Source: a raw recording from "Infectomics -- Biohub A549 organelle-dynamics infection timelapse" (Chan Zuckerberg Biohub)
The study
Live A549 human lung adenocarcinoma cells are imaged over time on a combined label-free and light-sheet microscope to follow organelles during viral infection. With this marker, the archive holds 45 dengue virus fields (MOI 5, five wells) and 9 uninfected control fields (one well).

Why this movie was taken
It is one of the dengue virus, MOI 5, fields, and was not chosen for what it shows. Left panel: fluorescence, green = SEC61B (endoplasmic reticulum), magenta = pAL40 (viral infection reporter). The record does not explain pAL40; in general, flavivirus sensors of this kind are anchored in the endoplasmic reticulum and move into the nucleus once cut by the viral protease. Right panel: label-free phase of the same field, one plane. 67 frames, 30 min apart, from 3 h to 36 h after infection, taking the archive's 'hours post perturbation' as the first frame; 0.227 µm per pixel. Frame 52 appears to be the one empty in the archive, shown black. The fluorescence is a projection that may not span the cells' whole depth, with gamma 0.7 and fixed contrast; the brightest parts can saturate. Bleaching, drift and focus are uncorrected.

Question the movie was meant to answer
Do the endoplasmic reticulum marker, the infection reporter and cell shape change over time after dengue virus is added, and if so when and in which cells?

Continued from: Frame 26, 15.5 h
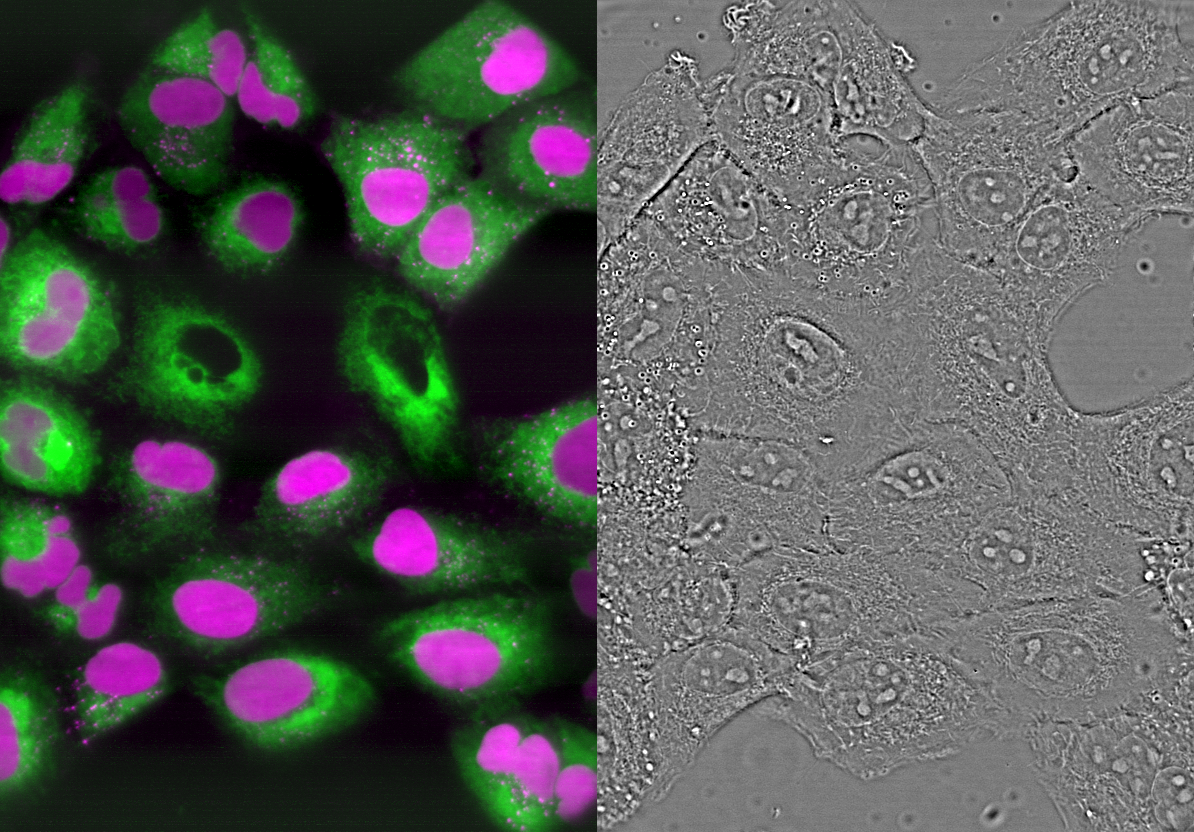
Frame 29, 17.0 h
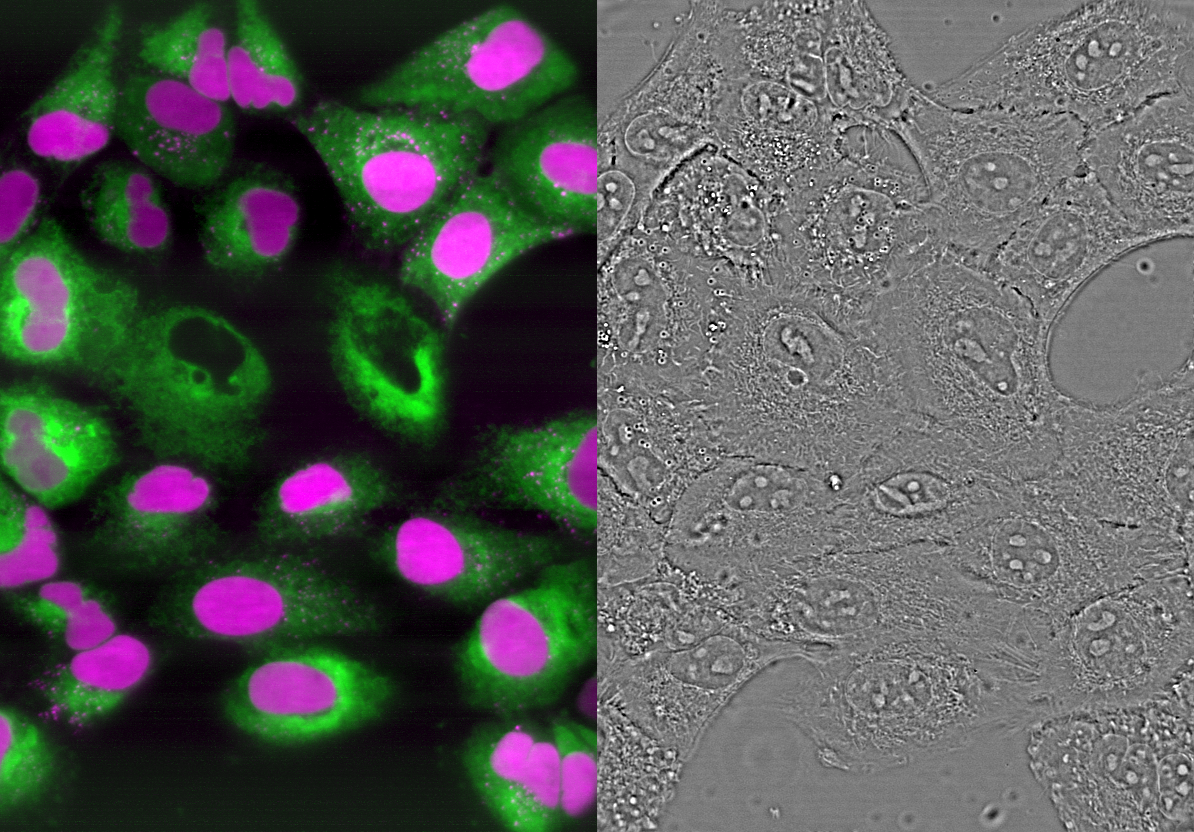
Reporter-positive A549 cells have entered a quieter phase. No nucleus clearly newly fills or empties, and I see no division over these 1.5 h, after the cluster of mitoses between 12 and 14.5 h. That is too short to infer cell-cycle arrest. Because cut pAL40 already dominates most nuclei and may saturate, the reporter now says little about further protease activity.

Motility continues: the lower-right cell shifts toward its neighbour and its nucleus turns from lengthwise to upright, with SEC61B becoming denser around it. The cell at the lower edge keeps an ER-rich crescent beside its nucleus. This could reflect viral ER remodelling, but the right reporter-poor cell has a similar crescent, so it is not specific. SEC61B also now overlaps one edge of the central nucleus, probably ER in an envelope fold.

In the left reporter-poor cell, an ER gap coincides with a round body in phase, supporting a vacuole. Its ER abruptly looks thinner and wider at 17.0 h, perhaps through spreading; one frame cannot establish ER loss.

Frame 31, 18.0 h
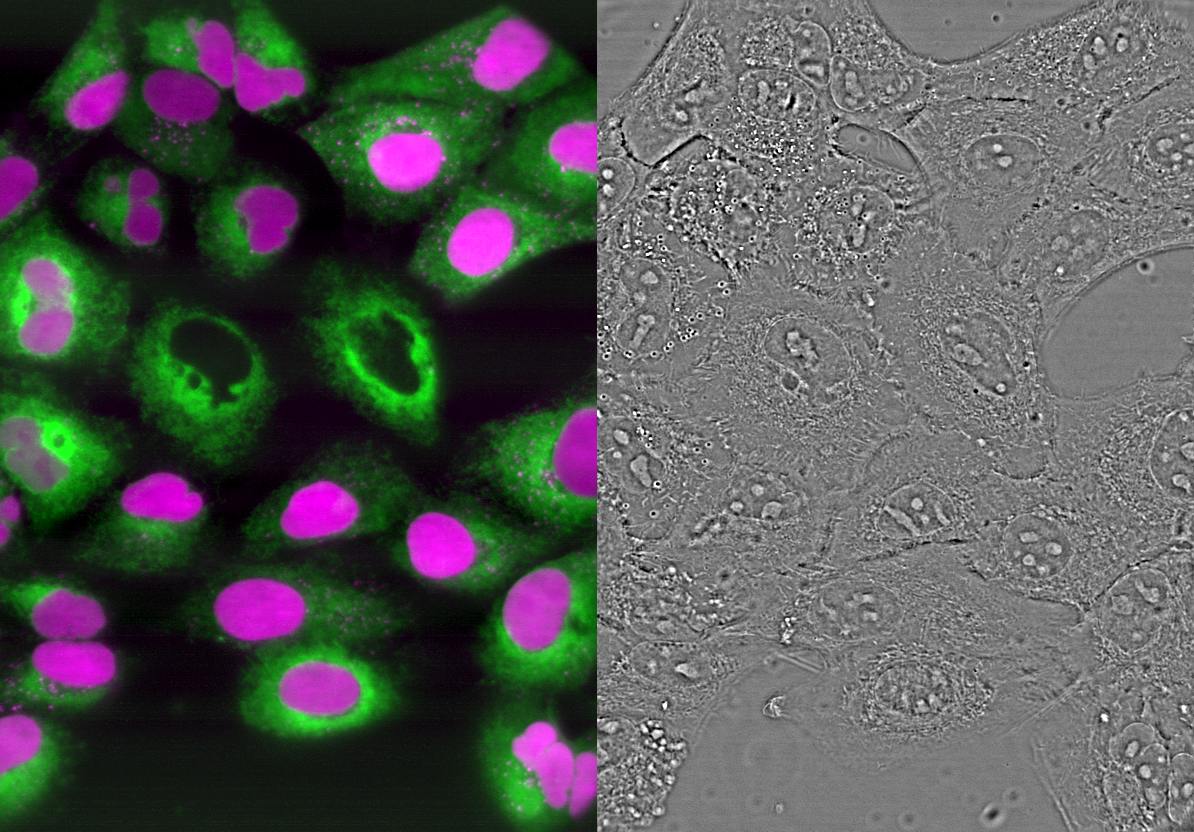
The A549 cells are remodelling their nuclei and ER reversibly, with no visible division or cytopathic rounding. In the central reporter-positive cell, the SEC61B-overlapped edge persists at 17.5 h but largely disappears by 18.0 h as the nucleus broadens and the cell spreads, supporting a temporary envelope fold. A two-lobed nucleus at lower left also becomes a smooth oval, probably as crowding or cytoskeletal forces change, so some lobing here is not lasting damage.

The left reporter-poor cell regains dense perinuclear ER by 17.5 h and draws in its periphery, so its thinning at 17.0 h was not lasting ER loss. Its vacuole-like gaps persist. The right one turns its ER crescent into a more even ring, making a fixed viral compartment less likely there.

A reporter-positive left-edge cell now forms a round gap within dense ER beside its lobed nucleus, clear by 18.0 h. Similar gaps in reporter-poor cells make this weak evidence for a viral effect.

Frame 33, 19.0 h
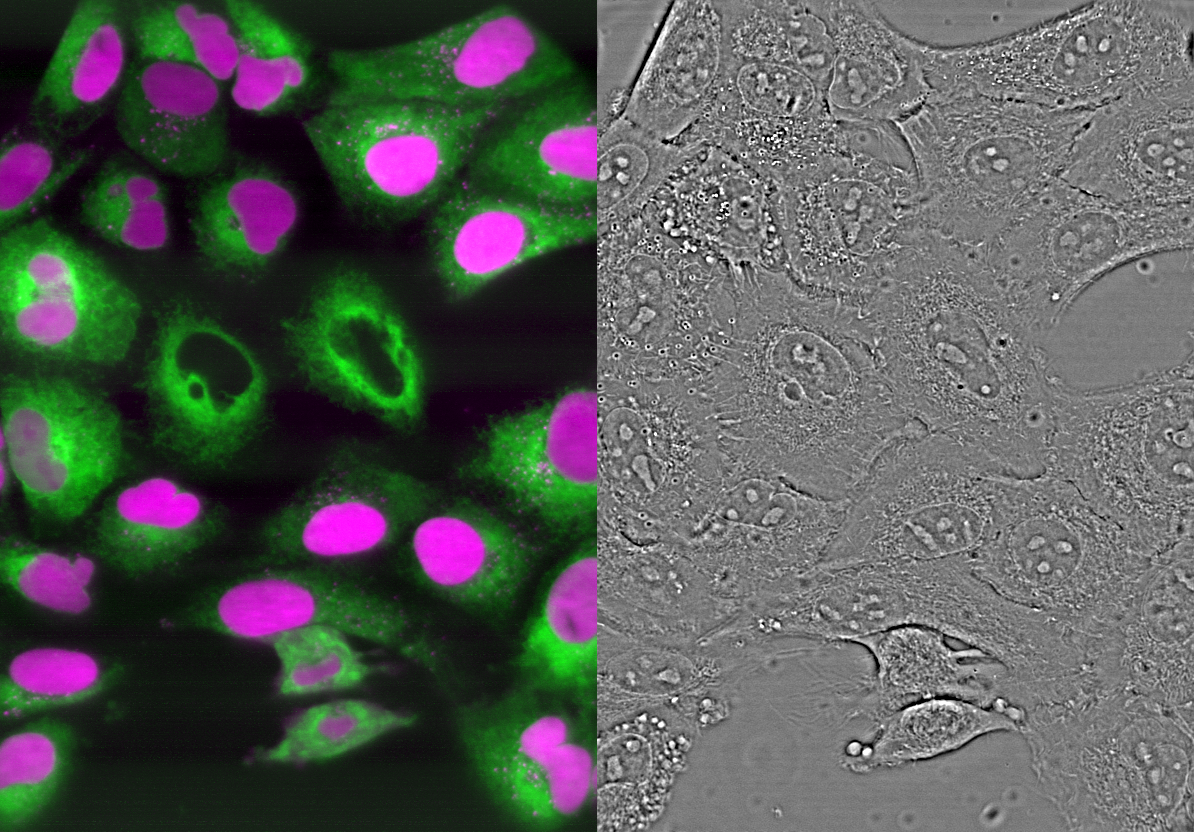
A reporter-positive A549 cell at the lower edge divides, so the mitotic lull before 18.0 h was not a cell-cycle arrest. Its coarse nuclear texture at 18.0 h was probably chromatin already condensing. By 18.5 h the cell has rounded on retraction fibres, with pAL40 spread to its periphery and SEC61B folded around a dark centre, as expected when the envelope opens and ER is kept off the chromosomes. By 19.0 h two daughters are respreading, and reporter is already concentrating in their small nuclei, again probably re-import of cut protein. The ER-rich crescent seen earlier may therefore have been partly pre-mitotic contraction.

The left-edge cell loses its distinct ER gap as its perinuclear ER spreads out, making a stable viral compartment unlikely. The left reporter-poor cell keeps its vacuole-like gap. At lower left, the nucleus that had become smooth now grows small lobes, so its shape is still fluctuating.

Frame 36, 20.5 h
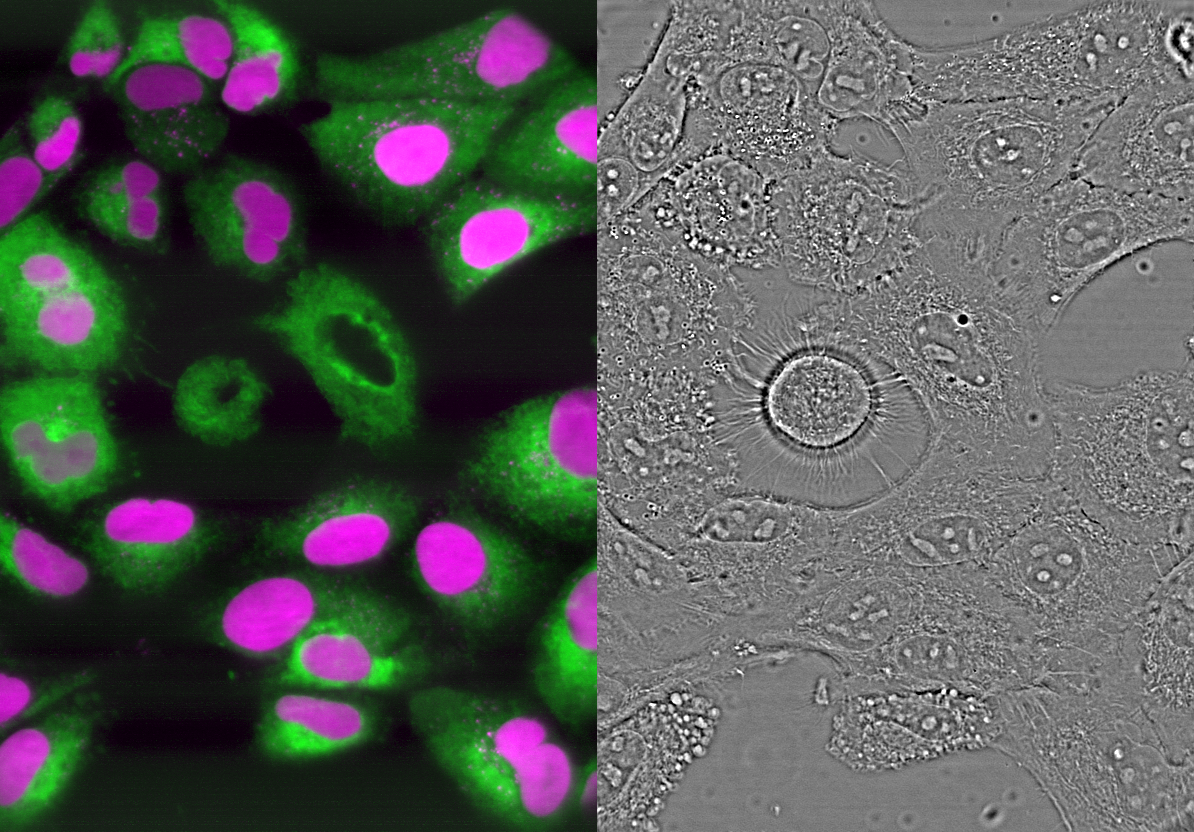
The left reporter-poor A549 cell enters mitosis, so its long-lasting ER gaps did not prevent cell-cycle progression. Its nuclear rim is intact at 19.5 h. By 20.0 h phase shows chromosomes in a radial rosette, typical of prometaphase, while SEC61B strands reach into the former nuclear area and the rim survives only in part, as expected when the envelope breaks down and merges with the ER. By 20.5 h the cell has rounded on radial retraction fibres, with ER packed around a dark centre. The preceding rosette makes cytopathic rounding unlikely. The vacuole-like gap is no longer distinct, but whether it dissolved or moved is unclear. Infection status stays unknown.

A switched upper-left cell disperses pAL40 at 19.5 h, forms two daughters by 20.0 h and has refilled nuclei by 20.5 h. The lower-edge daughters' nuclei also enlarge and fill, mostly by 19.5 h, again fitting re-import. The lobed lower-left nucleus smooths once more.

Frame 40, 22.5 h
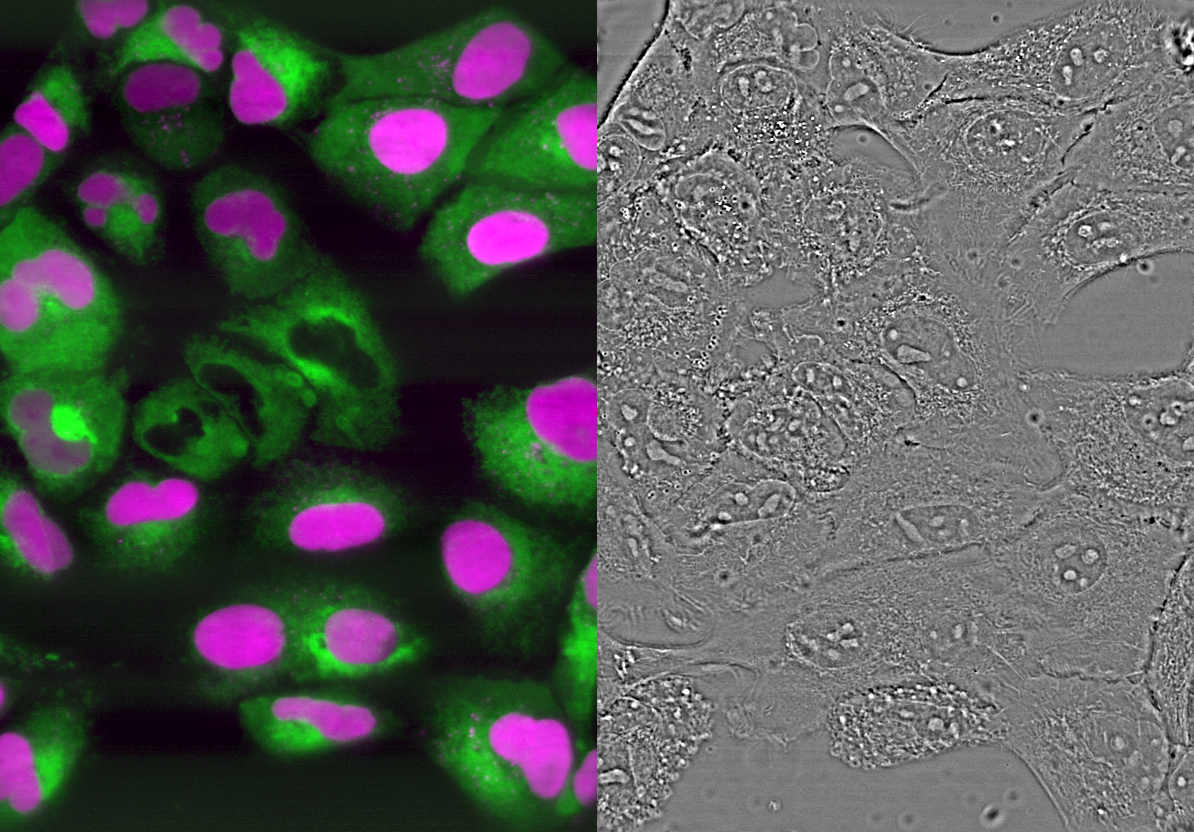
The left reporter-poor A549 cell completes mitosis, confirming that its rounding was not cytopathic. It is still a single round cell at 21.0 h, two daughters by 21.5 h, and flattened by 22.0 h with ER-rimmed, lobed nuclei. These stay empty of pAL40 while reporter-positive daughters refilled in about that time, so this lineage probably carries too little reporter to reveal infection. Rounded SEC61B-containing lobes at the daughters' edges are probably ER caught up in respreading.

The clearest ER change is in a reporter-positive left-edge cell: SEC61B gathers by 21.5 h into a compact mass in the notch of its lobed nucleus and persists to 22.5 h. Dengue-induced membrane remodelling could do this, but so could ER crowding into the notch. The small upper-left cell's two-lobed nucleus divides into several lobes with SEC61B between them from 22.0 h. This may be extreme lobing or early fragmentation; phase shows no blebbing or detachment. Elsewhere, most filled nuclei change little.

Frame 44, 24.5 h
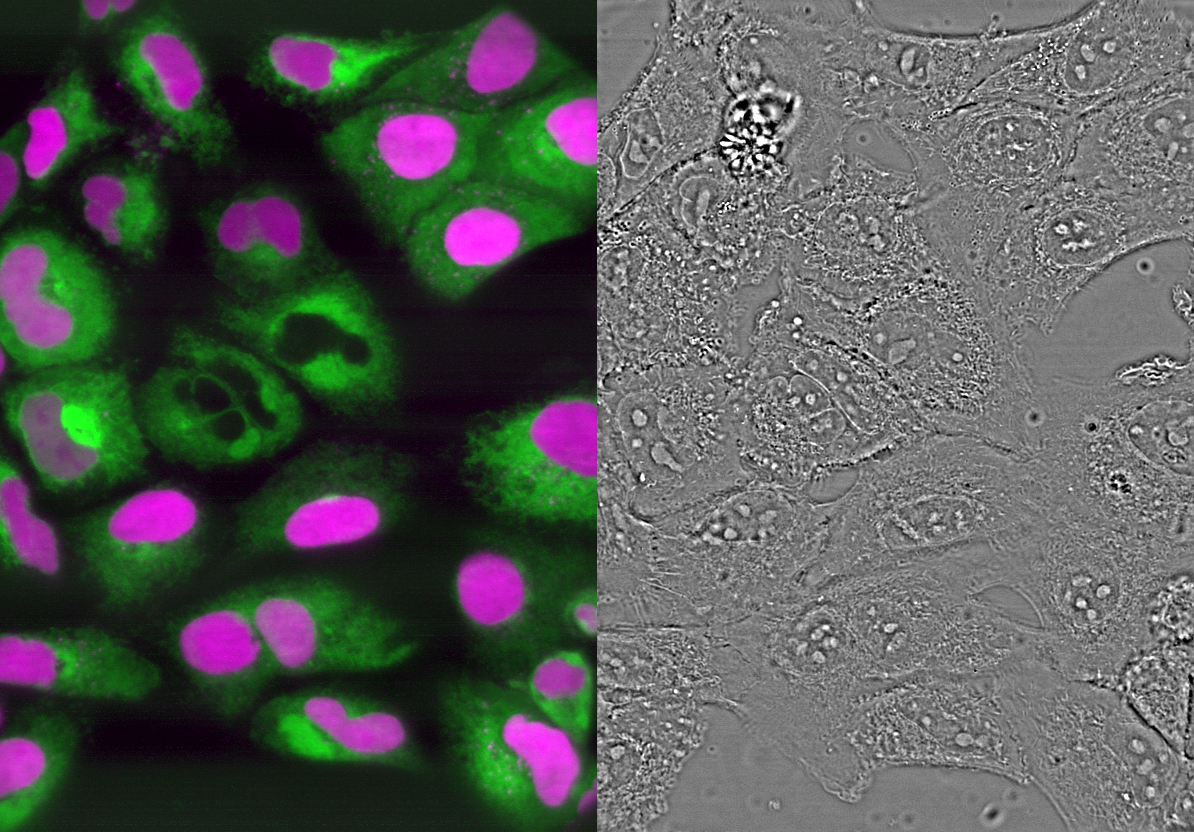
One A549 cell at upper left dies, the first clear cytopathic event here. Its pAL40-positive nucleus, dimmer than most, shrinks by 23.0 h as the cell rounds and blebs on retraction fibres. By 23.5 h its SEC61B and nuclear signal have collapsed to scattered puncta, and phase shows a shrunken, blebbed remnant that yields no daughters by 24.5 h. Apoptosis is likely, but one death cannot be attributed to dengue, and brightly switched neighbours stay spread.

A right-edge cell instead rounds from 23.0 to 24.0 h, then forms two reporter-positive daughters by 24.5 h.

The small upper-left nucleus regathers into a notched shape by 23.5 h, so its lobes were not lasting fragmentation. The left-edge ER mass persists. The left reporter-poor daughters press together from 23.5 h and now share one outline, their empty nuclear compartments separated by SEC61B-lined partitions. Phase still shows a thin straight line between the two nuclei at 24.5 h, so they are probably separate, tightly apposed cells, and the finer partitions are probably ER in folds of a lobed nucleus; incomplete cytokinesis is not excluded.

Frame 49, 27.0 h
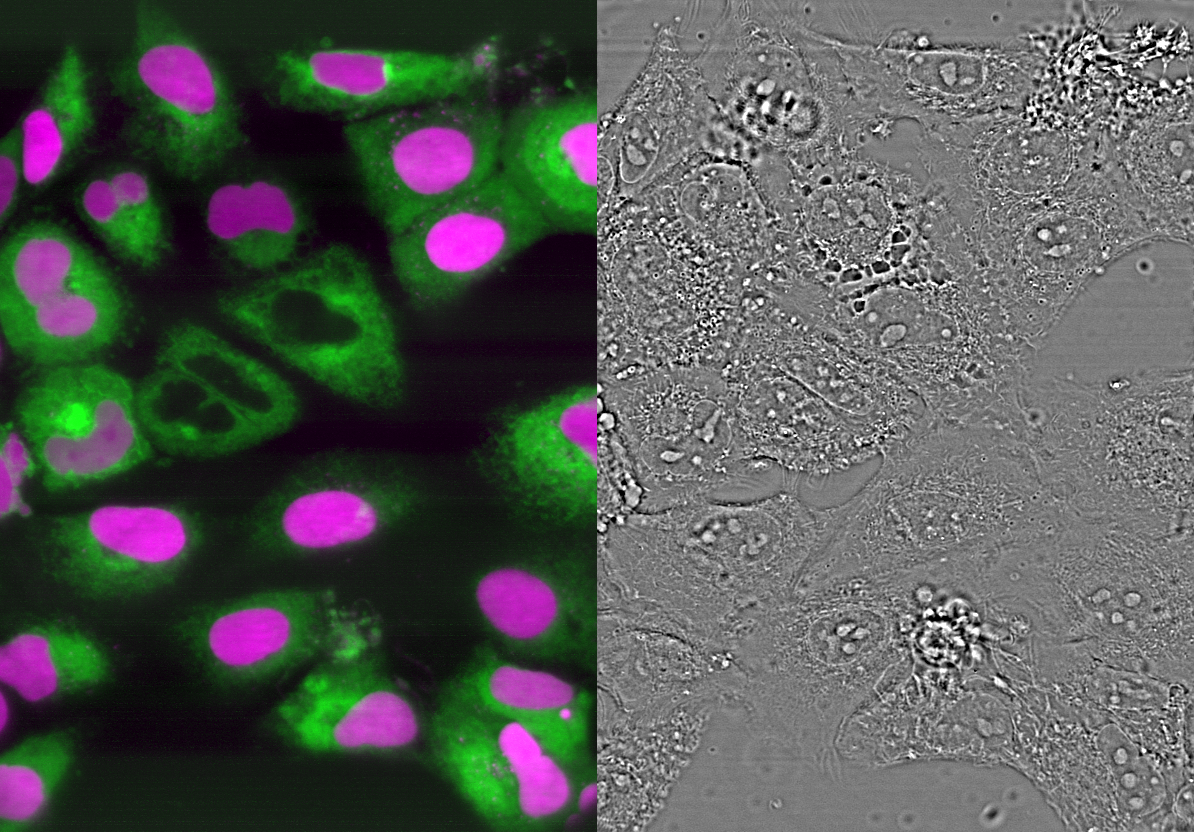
Cell death is now recurring among reporter-positive A549 cells. The upper-right cell, spread at 24.5 h, has a shrunken nucleus and a blebbed body by 25.0 h, then leaves only fading debris. The right member of the lower central pair looks intact at 25.0 h. By 25.5 h its nucleus has shrunk and its ER has collapsed into blebs; by 26.0 h it has lost most nuclear pAL40, probably through membrane failure. Neither yields daughters, so apoptosis followed by lysis is likelier than division. A left-edge cell shows a fragmented-looking nucleus and blebs at 27.0 h, perhaps a third death. These losses follow reporter switching by many hours, and three uninfected fields hold no lasting blebbed remnants at these times, fitting late dengue cytotoxicity. Brighter neighbours survive, so reporter level does not predict death.

The right reporter-poor cell swells a row of vacuoles: phase shows rounded, sharply bounded bodies beside its nucleus from 25.0 to 26.5 h that match gaps edged by SEC61B, so these are vacuoles rather than openings at a retracting margin. They could be swollen ER or other compartments pushing ER aside. They are gone from this cell by 27.0 h, as a similar row appears around the upper-central nucleus.

The lower-edge survivor gathers SEC61B into rounded masses as its lobed nucleus becomes compact, perhaps ER remodelling or contraction. The left-edge ER mass disperses partly, then regathers.

